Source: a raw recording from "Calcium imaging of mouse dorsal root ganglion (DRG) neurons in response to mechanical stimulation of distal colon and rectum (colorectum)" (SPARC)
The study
Mouse colorectum, spinal nerves and dorsal root ganglia (DRGs) were removed together and kept in warm Krebs solution. Mechanical, then chemical, stimuli were applied to the colorectum while whole ganglia were imaged, to characterise the sensitivity of sensory neurons and map where they lie.

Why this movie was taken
It is one of many recordings across ganglia, animals and stimuli, not chosen for what it shows. It films the T13 DRG of a female mouse (14.8 weeks, saline group). VGLUT2 sensory neurons express the calcium sensor GCaMP6f (brighter when calcium rises); only a small share of a ganglion's neurons serve the colon. The file name indicates mucosal shear, fluid flow along the colorectal lining; onset times are not recorded. Top: widefield fluorescence, reduced in size. Bottom: the same field, aligned, showing each spot's rise over baseline relative to its surroundings (black none, white 4%), lightly smoothed. It hides field-wide changes; focus shifts, movement or debris can light it up, and rings or crescents are probably dust. 175 frames, 0 to 34.8 s, one kept in 12, so brief events can be missed. Scale not recorded.

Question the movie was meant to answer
Do any neurons in this ganglion change calcium during the recording, and if so which, when and for how long?

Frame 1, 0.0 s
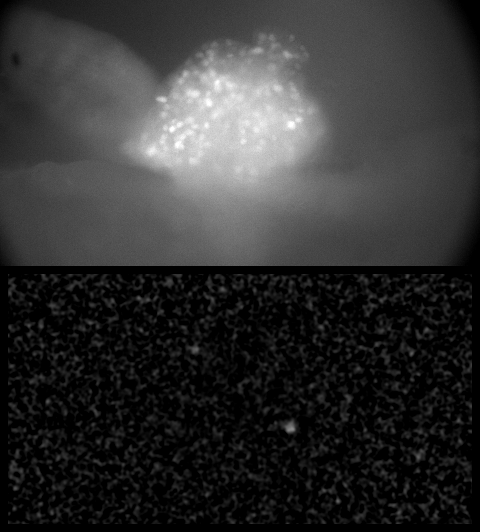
This is a T13 dorsal root ganglion, a cluster of sensory cell bodies still connected through spinal nerves to the colorectum. Each neuron sends one branch to peripheral tissue and another toward the spinal cord. Spikes started by stretch or shear at a peripheral ending can also invade the soma, opening voltage-gated calcium channels there; GCaMP6f binds the calcium that enters and brightens. The experiment asks which VGLUT2 neurons respond when, as the file name suggests, fluid flows along the mucosa. Only a few should, since most T13 neurons probably serve skin, muscle or other viscera.

Most of the ganglion appears quiet. Its many bright somata show resting GCaMP6f signal, which depends on expression and depth as well as calcium, so brightness alone does not mean firing. The activity map instead singles out one compact spot low on the ganglion's flank, roughly 2–3% above baseline, and a much fainter one among the somata on the opposite, upper side. The stronger spot could be a neuron whose calcium is already raised, by spontaneous firing or by earlier stimulation. A small focus shift or debris remains possible; a decay over the following seconds would favour calcium. With no onset time recorded, it cannot be tied to shear.

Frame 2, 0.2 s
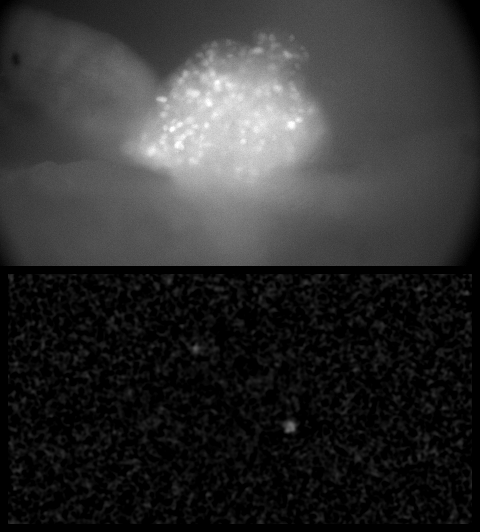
No new neuron joins in over this 0.2 s. The low-flank spot and the much fainter one among the upper somata stay in place at nearly the same strength, while the speckle around them reshuffles. Their persistence argues against random camera noise and fits calcium that was already raised in two cell bodies before the recording began, though the fainter one is still only a candidate.

The lack of visible decay does not count against calcium. In other preparations, GCaMP6f signals in sensory somata usually fall over several tenths of a second to seconds, because the cell must pump out or buffer the calcium and the sensor must release it. Continued firing could also hold the level up. A fixed speck or slight defocus would look just as steady, so the next few seconds are the real test. The other somata show no distinct rise, so there is no sign yet of a wider response.

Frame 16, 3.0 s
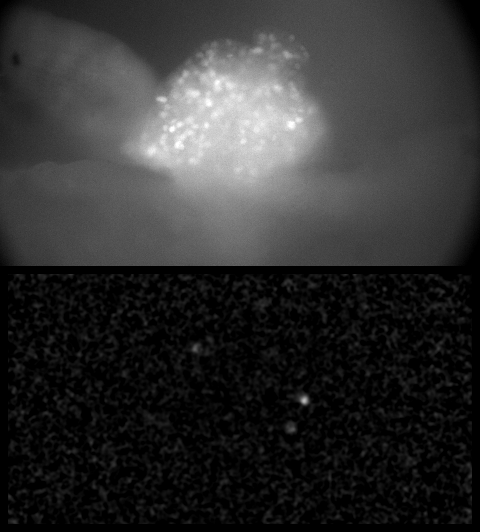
A third cell now switches on: a neuron on the same flank as the low spot, a short distance above it and close to a few bright somata, takes up calcium. It is indistinguishable from background at 2.0 s, visible at 2.2 s and grows at every step to 3.0 s, now the strongest signal in the ganglion. In other neurons, GCaMP6f peaks within roughly 0.1 s of a single spike, so a climb lasting about 0.8 s probably means repeated spikes adding calcium faster than the cell clears it. Neighbouring somata do not light up with it, which argues against tissue movement or refocusing. Shear could be driving it, but so could spontaneous firing.

Meanwhile the low-flank spot, nearly steady until 2.0 s, loses about a third of its signal by 2.6 s without moving, then levels off. A neuron whose firing drops to a lower rate would do this; it favours calcium over a fixed speck, although focus drift remains possible. The faint upper candidate persists with little clear change.

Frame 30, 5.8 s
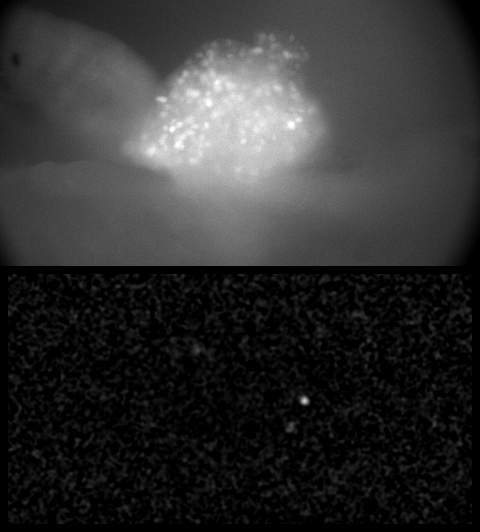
The newly active neuron on the flank keeps reloading with calcium rather than giving one rise and fall. Its signal climbs to about 3.4 s, drops to little more than half by 3.8–4.0 s, rebuilds through 4.4 and 4.8 s to the top of the 4% scale at about 5.2 s, then falls again by 5.8 s. The drop shows that the cell can clear calcium, and GCaMP6f release it, within about half a second, so the second climb needs fresh calcium entry. Probably the neuron fires in bursts, or its spike rate waxes and wanes; the spacing of kept frames could hide faster individual events. The spot stays in place and its neighbours do not rise and fall with it, making shared movement or refocusing unlikely. Whether shear or an intrinsic rhythm drives it remains open.

The low-flank spot holds a plateau at about half its starting strength, and the upper candidate has eased to roughly two-thirds. A plateau lasting several seconds is not what passive clearance alone would give, so low-rate firing is plausible in the low-flank cell, though a focus offset could look similar. No further neuron has clearly joined.

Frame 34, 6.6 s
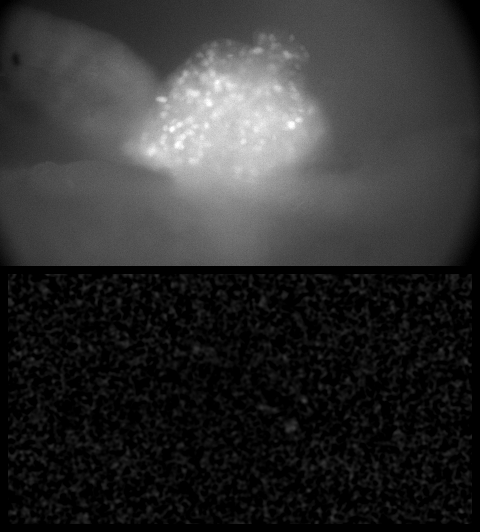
The flank neuron has stopped reloading and is clearing its calcium: its signal falls at every step from 5.8 s, is roughly halved by about 6.2 s and barely stands above the speckle at 6.6 s. A smooth fall with no new rise is what pumping, buffering and release from GCaMP6f would give once spikes stop or become sparse. This ends an active period of over 4 s, during which calcium rose twice. The cell fades in place while its neighbours hold steady, again arguing against refocusing. Ending of a stimulus, adaptation at the peripheral ending or the end of a spontaneous burst could all explain the silence.

The low-flank spot changes little and now slightly outshines it. Since the neighbour emptied within a second, several seconds of weak signal here are less easily explained by passive clearance alone; low-rate firing, slower calcium handling or a focus offset are possible. The upper candidate is down to about half its starting strength, and no new neuron is convincingly active.

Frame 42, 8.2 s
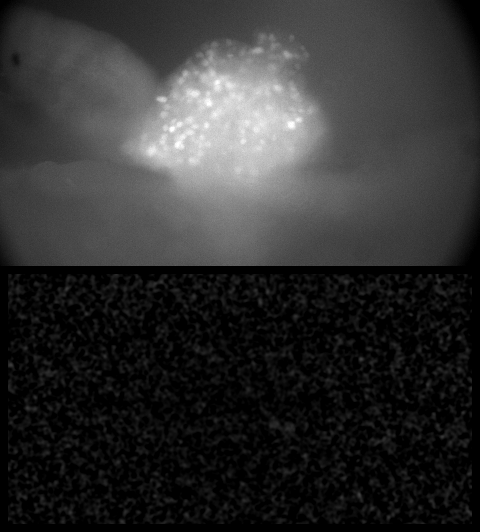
The ganglion settles back toward rest. The flank neuron clears the last of its calcium, leaving only a trace at 6.8 s and nothing above the speckle from 7.2 s. With no reloading in the kept frames through 8.2 s, its spiking has probably stopped or become too sparse to detect.

The low-flank spot holds its weak signal until about 7.2 s, fades through 7.6 s and is barely visible by 8.0–8.2 s. This late fall makes a fixed speck less likely, and would fit a neuron whose low-rate firing had kept calcium slightly raised and then ceased. However, an equally faint patch now lies just beside it, toward the ganglion's interior. It could be a second soma with a small calcium rise, but it is near the noise level, and a slight focus or position shift could produce both changes.

The upper candidate is lost in background, and no other neuron convincingly responds.

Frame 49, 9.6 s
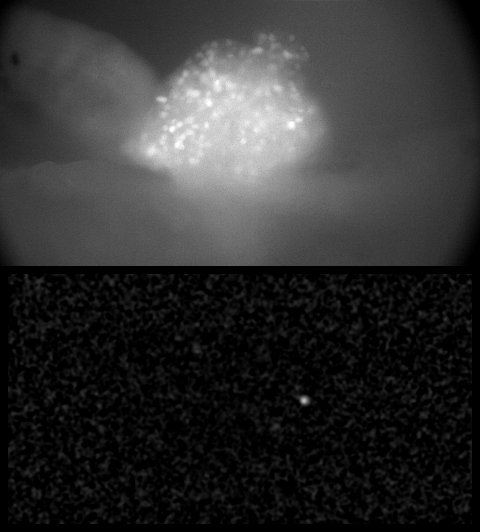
The flank neuron appears to be firing again: calcium returns at what looks like the same soma, beside the few bright cell bodies, after about 2 s near baseline. It is absent at 9.2 s, clear at 9.4 s and much stronger at 9.6 s, so the cell again gains calcium over successive frames, probably from repeated spikes. A second onset about 7 s after the first shows that the earlier silence was not lasting failure. Recurrent spontaneous bursts would fit, as would renewed drive from the periphery; two episodes cannot establish a rhythm.

Lower on the flank, both faint patches coexist through 8.6–8.8 s, favouring two sources over one shifting spot. The original then sinks into background by 9.4 s while the inner one weakly persists, perhaps a second soma with slightly raised calcium. The upper candidate also reappears faintly from 9.2 s, just before the flank neuron, but it is too weak to claim linked firing.

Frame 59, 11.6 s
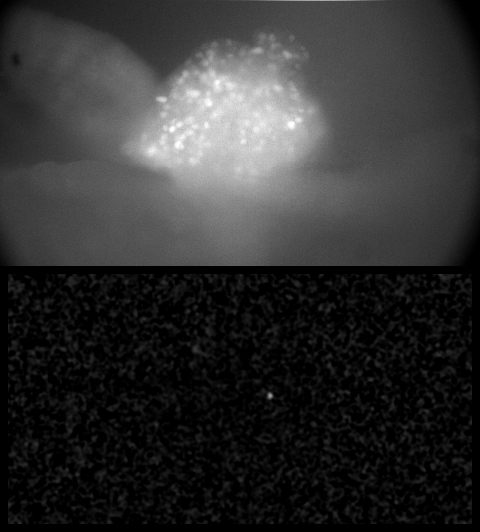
A different neuron now takes up calcium, just as the flank neuron finishes its second episode. The new cell lies deeper in the ganglion, level with the flank neuron. It is absent at 11.0 s, faint at 11.2 s and clear at 11.6 s, again a build-up over successive frames that probably reflects repeated spikes. Its signal is more compact than the flank neuron's, perhaps from a smaller or better-focused soma. Debris is not excluded until it is seen to decay in place.

The flank neuron holds its calcium high through 10.0 s, clears most of it by 10.6 s and is at background by 11.0 s. This bout lasted little more than a second, against about 4 s for the first, so its firing is irregular so far. The two cells being active in turn suggests separate drives or intrinsic firing, though a moving stimulus could also recruit endings sequentially.

The inner low-flank patch is lost in background, while the upper candidate remains faint.

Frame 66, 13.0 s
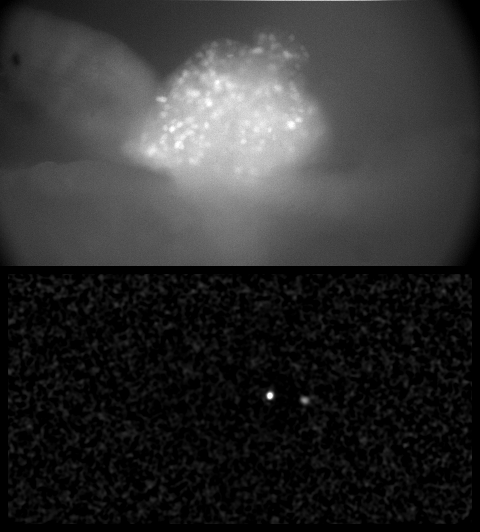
The deeper neuron keeps accumulating calcium: its signal climbs from 11.6 s to the top of the 4% scale by about 12.4 s and stays there through 13.0 s. Holding that level for over half a second probably takes continued spiking, as the sensor would otherwise begin to fall; any further rise is hidden by the scale limit. The signal grows in place over a compact soma, making drifting debris less likely, though decay in place is still the better test.

The flank neuron also starts a third episode. It is silent at 12.0 s, active by 12.4 s, weaker at 12.6–12.8 s and stronger again at 13.0 s, so calcium is probably entering in uneven bursts. Onsets about 7 s and then 3 s apart argue against a regular rhythm.

The two cells now overlap, so the earlier impression that they take turns no longer holds. Their differing onsets and time courses suggest at least partly independent firing, although a shared stimulus acting on endings with different thresholds remains possible. The upper candidate fades into background.

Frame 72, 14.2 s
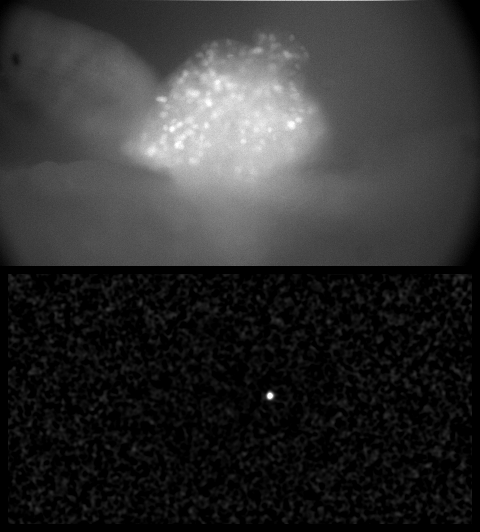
The two active neurons now part ways: the flank neuron ends its third episode while the deeper one stays loaded with calcium. The flank neuron peaks at about 13.2 s, weakens through 13.4 and 13.6 s, is a trace at 13.8 s and is lost in background by 14.0 s. This bout lasted roughly 1.5 s, close to the second and far shorter than the first, and its signal again halved within about half a second, so its spiking has probably stopped or become sparse. In other colorectal DRG recordings, somatic GCaMP6f usually returns to baseline in 1–2 s [PMC6513768], so this clearance is ordinary.

The deeper neuron remains at the top of the display scale through 14.2 s, now nearly 2 s. Continued spiking is the likeliest reason, but slower calcium clearance, or a decline from a peak hidden above 4%, would look the same. Because it has not yet decayed, settled debris is not fully excluded.

One cell falling while the other holds strengthens the case for at least partly separate drives, or for endings that adapt differently to a shared stimulus. No other neuron joins.

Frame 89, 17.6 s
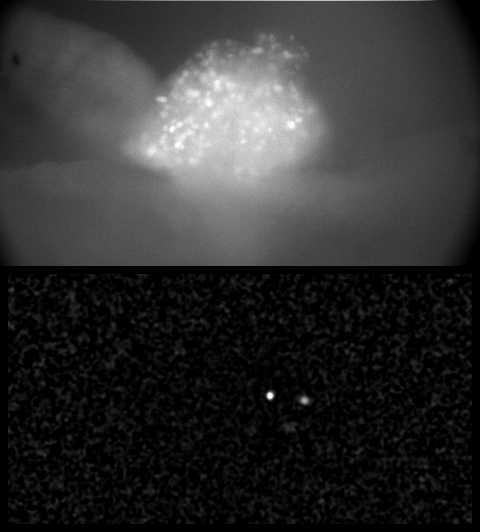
The flank neuron begins a fourth episode while the deeper neuron stays loaded with calcium. The flank cell is silent through 15.4 s, takes up calcium from 15.6 s, hovers at a modest level to 16.2 s, then strengthens to 16.6 s. It weakens by about 17.2 s and recovers by 17.6 s, so fresh calcium is again entering in uneven pulses, probably from intermittent spiking. Onsets about 7, 3 and 3.5 s apart now look like repeated bursting without a strict rhythm, whether intrinsic or driven from the periphery.

The deeper neuron has stayed at the scale limit for about 5 s, through its neighbour's silence and return. If its clearance is anything like the flank cell's, this needs sustained firing, as a slowly adapting afferent would give; settled debris remains possible until the signal decays.

The low-flank source returns from about 16.6–17.0 s, weak and diffuse. It lies where the original low-flank spot was, not at the inner patch, so this is probably the same soma loading calcium again after about 6 s near baseline. The upper candidate, which had faded earlier too, does not return with it, which makes a shared focus shift less likely.

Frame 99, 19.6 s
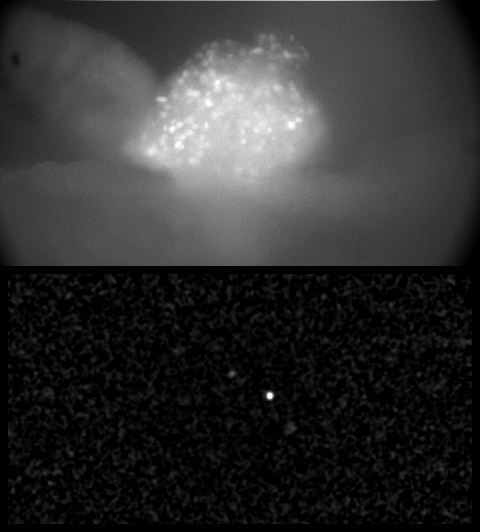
The flank neuron ends its fourth episode and clears its calcium, fading steadily from 17.6 s to a trace by 18.6 s and background by 19.0 s. This bout lasted about 3 s, so its active periods vary in length as well as spacing, consistent with irregular bursting. The deeper neuron does not follow: it has now sat at the scale limit for about 7 s, which favours sustained firing but still leaves slow clearance or settled debris possible.

Two weaker sources are becoming more credible. The low-flank patch holds its place throughout, slightly clearer around 19.0 s, so random noise is unlikely; its blur suggests an out-of-focus soma. A small spot near the middle of the ganglion, separate from the earlier upper candidate, is faint from about 17.8 s, clear by 18.6 s and persists through 19.6 s, probably another neuron with modest calcium entry. It builds while the flank cell falls silent, but one coincidence does not show a link.

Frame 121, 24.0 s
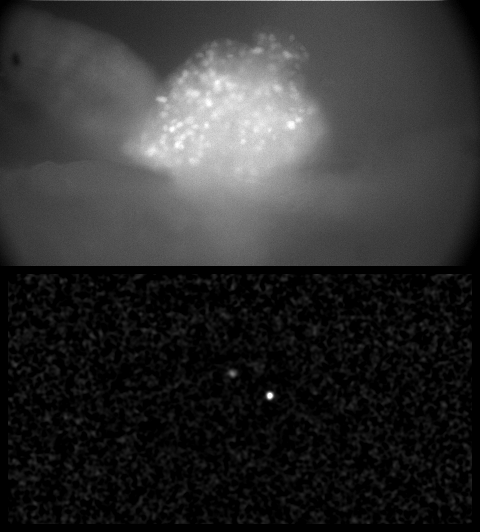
Two neurons now keep their calcium raised while the flank neuron, silent from about 19.2 to 22.4 s, gives one brief weak pulse. That pulse starts at 22.6 s, peaks at 22.8 s and is nearly gone by 23.4 s, probably reflecting only a few spikes, so its drive has become sparser rather than ended.

The deeper neuron has been at the scale limit for nearly 12 s. The raw fluorescence, not limited by the 4% ceiling, holds a nearly flat plateau about 6–7% above its earlier level. Clearance alone would have to be exceptionally slow to hold it there, so tonic spiking is more likely. A compact soma can be seen there in the raw image, but it was not distinct before the rise, so what is seen is largely the response itself and cannot exclude settled debris.

The mid-ganglion source holds its place for over 5 s and is modestly stronger by 24.0 s, making noise unlikely. Its soft outline suggests a soma below focus, probably firing at a low rate, but slow focus drift could also raise it. The diffuse low-flank patch fades by about 21 s without the mid-ganglion cell following, which argues against one common input to all of them.

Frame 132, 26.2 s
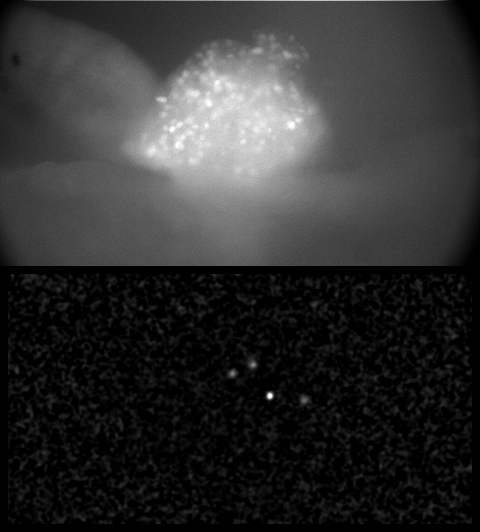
The ganglion's active set widens: a further cell takes up calcium just above the mid-ganglion source, while the flank neuron keeps giving brief pulses. The new source is barely hinted at by 24.0 s, faint at 24.4 s, and strengthens from 25.4 s to 26.2 s, when it about matches its neighbour. The two stay separate and the neighbour barely changes, so a second soma gaining calcium slowly is more likely than one cell shifting. Its soft outline suggests a soma out of focus, though local focus drift could also brighten it.

The flank neuron rises at 24.6 s, peaks at 24.8 s and is lost by 25.6 s, then rises again at 26.0 s and is still raised at 26.2 s. Following the one near 22.8 s, these pulses are of similar small size and come about 1.5–2 s apart, each probably reflecting a few spikes. The deeper neuron stays close to the scale limit through both pulses, with only a slight easing that does not follow them, again suggesting separate firing.

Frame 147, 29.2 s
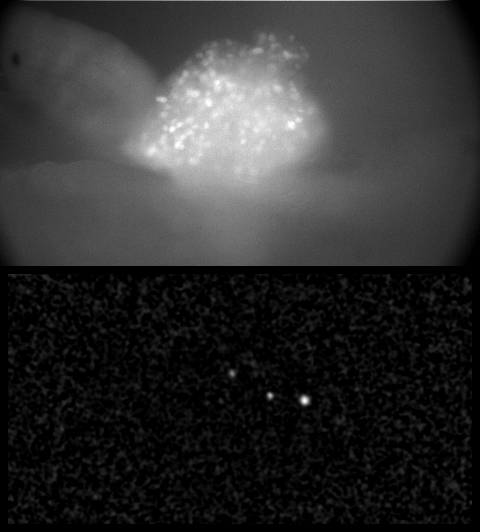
The deeper neuron finally begins to unload its calcium after about 15 s at the scale limit. It eases from about 27.6 s, shrinks to a dimmer core by 28.2 s and has lost roughly half its signal by 29.2 s, without moving. This decay in place is the test that settled debris had not yet passed, so a neuron is now much the likelier source. The fall stretches over nearly 2 s, slower than the flank cell's usual clearance, so its firing is probably tapering, although slower calcium handling would look similar.

The flank neuron does the opposite: its last weak pulse dies away by about 27 s, then it takes up calcium again by 28.2 s and reaches the scale limit by 28.8 s, a strong burst after three weak pulses. One cell rising as its neighbour falls again argues against shared focus drift.

The newest mid-ganglion cell fades almost to background after about 5 s of modest activity, while its neighbour persists, supporting two separate sources.

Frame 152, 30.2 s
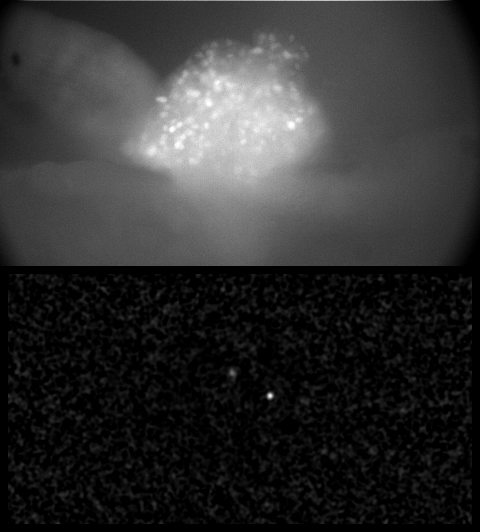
The deeper neuron resumes taking up calcium instead of shutting down, so its firing pauses rather than simply tapering off. From its low point at about 29.4 s it strengthens through 29.6 to 29.8–30.0 s and then levels off, still well short of its earlier plateau. Clearance cannot raise the signal, so calcium is entering again, probably as spike rate partly recovers: tonic firing with a lull.

The flank neuron ends its burst over the same second, dropping to roughly half by 29.6 s and to a trace by 30.2 s, its usual quick clearance after about 2 s of activity. This opposite swing might suggest linked firing, but the deeper cell's raw fluorescence showed no comparable dip during the earlier flank bursts near 12.4, 13.2, 16.6 and 17.6 s. The dip is not produced by a bright neighbour being subtracted in the map, because the raw fluorescence at the soma itself falls and then recovers while its surroundings stay flat. The timing is therefore more likely coincidence between separately firing cells, although one event cannot exclude a link.

The mid-ganglion neuron stays weakly raised, following neither cell, and no new neuron joins.

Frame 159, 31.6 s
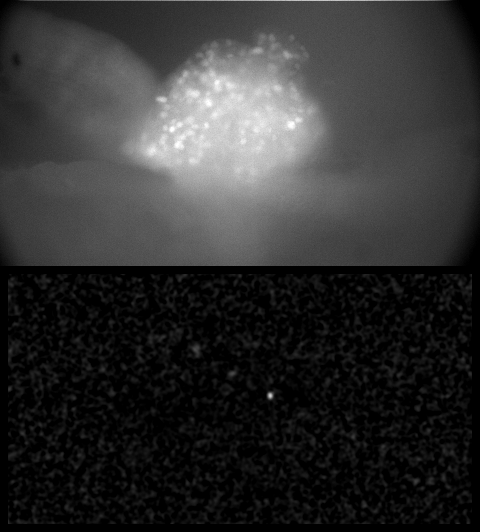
Another neuron probably begins to load calcium, on the side of the ganglion opposite the flank neuron and among the bright upper somata. Its signal is barely hinted at by 30.6–30.8 s and builds in place to a weak, soft patch by 31.6 s. A rise over about a second suggests sparse spikes whose calcium accumulates, with the soma perhaps out of focus. It lies in the region of the early upper candidate and could be that cell returning. At this strength, a small local focus change remains possible.

The mid-ganglion neuron weakens over the same second, so the two do not share one time course; its firing may be thinning out after more than 10 s of modest activity. The deeper neuron keeps its calcium high, with at most a slight easing after 30.8 s, so its recovery from the lull lasts, probably through continued spiking. The flank neuron stays silent after its burst. No common onset appears that would mark a shear response.

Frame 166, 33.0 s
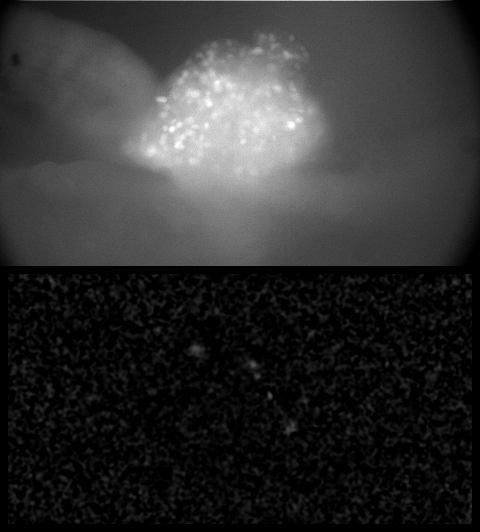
The deeper neuron is emptying its calcium again while several weaker sources come up around it. Its signal eases by 32.0 s, is well down by 32.4 s and leaves only a faint core at 33.0 s, lower than in the lull near 29 s, so its spiking has probably slowed sharply or stopped. Its recovery was therefore short-lived.

The flank neuron gives a weak pulse, visible from 32.4 to 32.8 s and nearly gone by 33.0 s, probably a few spikes. The low-flank patch returns at its original place from about 31.8 s and holds, and the upper candidate persists, somewhat broader. The earlier mid-ganglion spot is lost. The cell just above it that was active from about 24 to 29 s takes up calcium again from 32.2–32.4 s, and a new faint spot appears just below that cell, toward the deeper neuron, by 33.0 s.

This near-joint onset could reflect shared peripheral drive. Soft sources emerging as a compact one dims could also mean a slight focus shift, but the image shows no matching step in sharpness or position, so any such shift must be small. The weakest sources remain candidates; the flank cell's brief rise and fall fits firing better.

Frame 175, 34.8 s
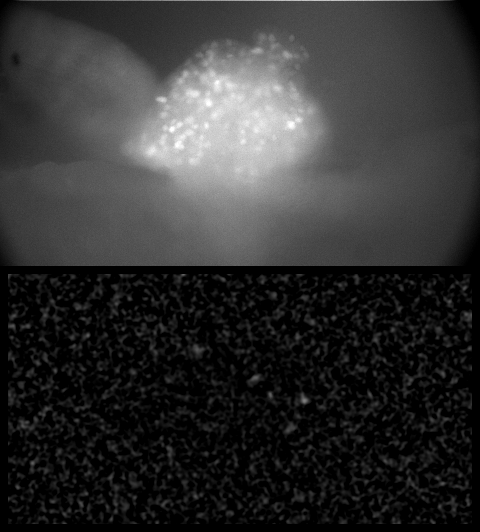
The lower member of the soft mid-ganglion pair probably has a short burst of calcium entry. It strengthens from 33.8 s into a compact spot at 34.2 s, then weakens by 34.8 s, while its partner fades toward background. These different time courses favour separate somata over the shared focus shift considered earlier. The deeper neuron drops to a trace by 34.2 s, so its tonic firing has probably become sparse; a small return at 34.6–34.8 s may be renewed calcium entry, though the last frame is noisier. The upper candidate and low-flank patch stay weak.

The flank neuron appears to gain calcium again at 34.6–34.8 s, after none at 34.4 s, probably another burst that the recording cuts off.

So a few neurons do change calcium: one in repeated bursts of up to about 4.5 s, one in a sustained rise of over 20 s, and several weaker candidates. Without stimulus timing, shear-evoked and ongoing firing cannot be separated.

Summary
Sensory somata in this T13 ganglion take up calcium when spikes from the periphery, or from the soma itself, open calcium channels; GCaMP6f reports the rise, and clearance ends it. Most of the ganglion showed no local rise. The flank neuron worked in irregular bursts: about 2.2–6.8, 9.4–10.8, 12.2–13.8, 15.6–18.6 and 28.2–30.2 s, with weaker pulses near 23, 25, 26 and 32.5 s and a last rise from 34.6 s. Its signal usually halved in about half a second and emptied in 1–2 s, so each return needed fresh entry. The deeper neuron switched on at about 11 s, held its signal at the display limit from about 12.4 to 27.5 s (a flat plateau 6–7% above its earlier level), dipped near 29.4 s, partly recovered, and fell to a trace by 34 s, probably reflecting sustained firing. Weaker sources included a low-flank spot (0–9, 17–20 and after 32 s), an upper patch (0–13 and after 30.5 s), and mid-ganglion spots from about 18 s onward. These cells shared no consistent onset or time course.

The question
Yes: at least two neurons change calcium, so the movie answers the question in part. The flank neuron is absent at 8.2 and 14.2 s but strong at 29.2 s and returning at 34.8 s. The deeper neuron is absent at 8.2 s, strong at 14.2 s, reduced at 29.2 s and weak at 34.8 s, a rise of over 20 s. The mid-ganglion source at 29.2 s is a probable third. The flank, deeper and mid-ganglion sites each light up again, at the same positions, in at least one other recording of this ganglion, which favours cells over debris. The low-flank and upper patches are weaker and remain candidates. Durations are limited by kept frames. The movie cannot show whether shear caused any response, or whether these cells serve the colon.

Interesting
The flank neuron also bursts irregularly in all five other recordings of this ganglion examined, three probably with distension and two with shear. Its activity is therefore not specific to this recording and is probably ongoing firing, though their onset times are unknown too. Mucosal colonic afferents are generally silent at rest and answer light stroking with a brief burst [PMC6288476], which this cell does not resemble. Recordings with no stimulus, and with nerve conduction blocked, would test it.

A bursting and a sustained neuron lie close together. They could be rapidly and slowly adapting afferents, or differ in excitability or calcium clearance. The deeper neuron dips as the flank neuron bursts strongly near 29 s. The raw fluorescence at its soma dips too, so surround subtraction is not the cause; but earlier bursts brought no comparable dip, so I doubt inhibitory or glial signalling. Stimulating one cell would test it.

The low-flank and upper patches are present at 0.0 s and again at 34.8 s, in the same places. A slow focus excursion could raise both, but the low-flank patch returned alone at 17–20 s, and its site also lit up in one distension recording, so intermittent activity is likelier for it; I am less sure of the upper one. Tracking focus would help, and a final potassium depolarisation would show whether each patch is a living neuron.

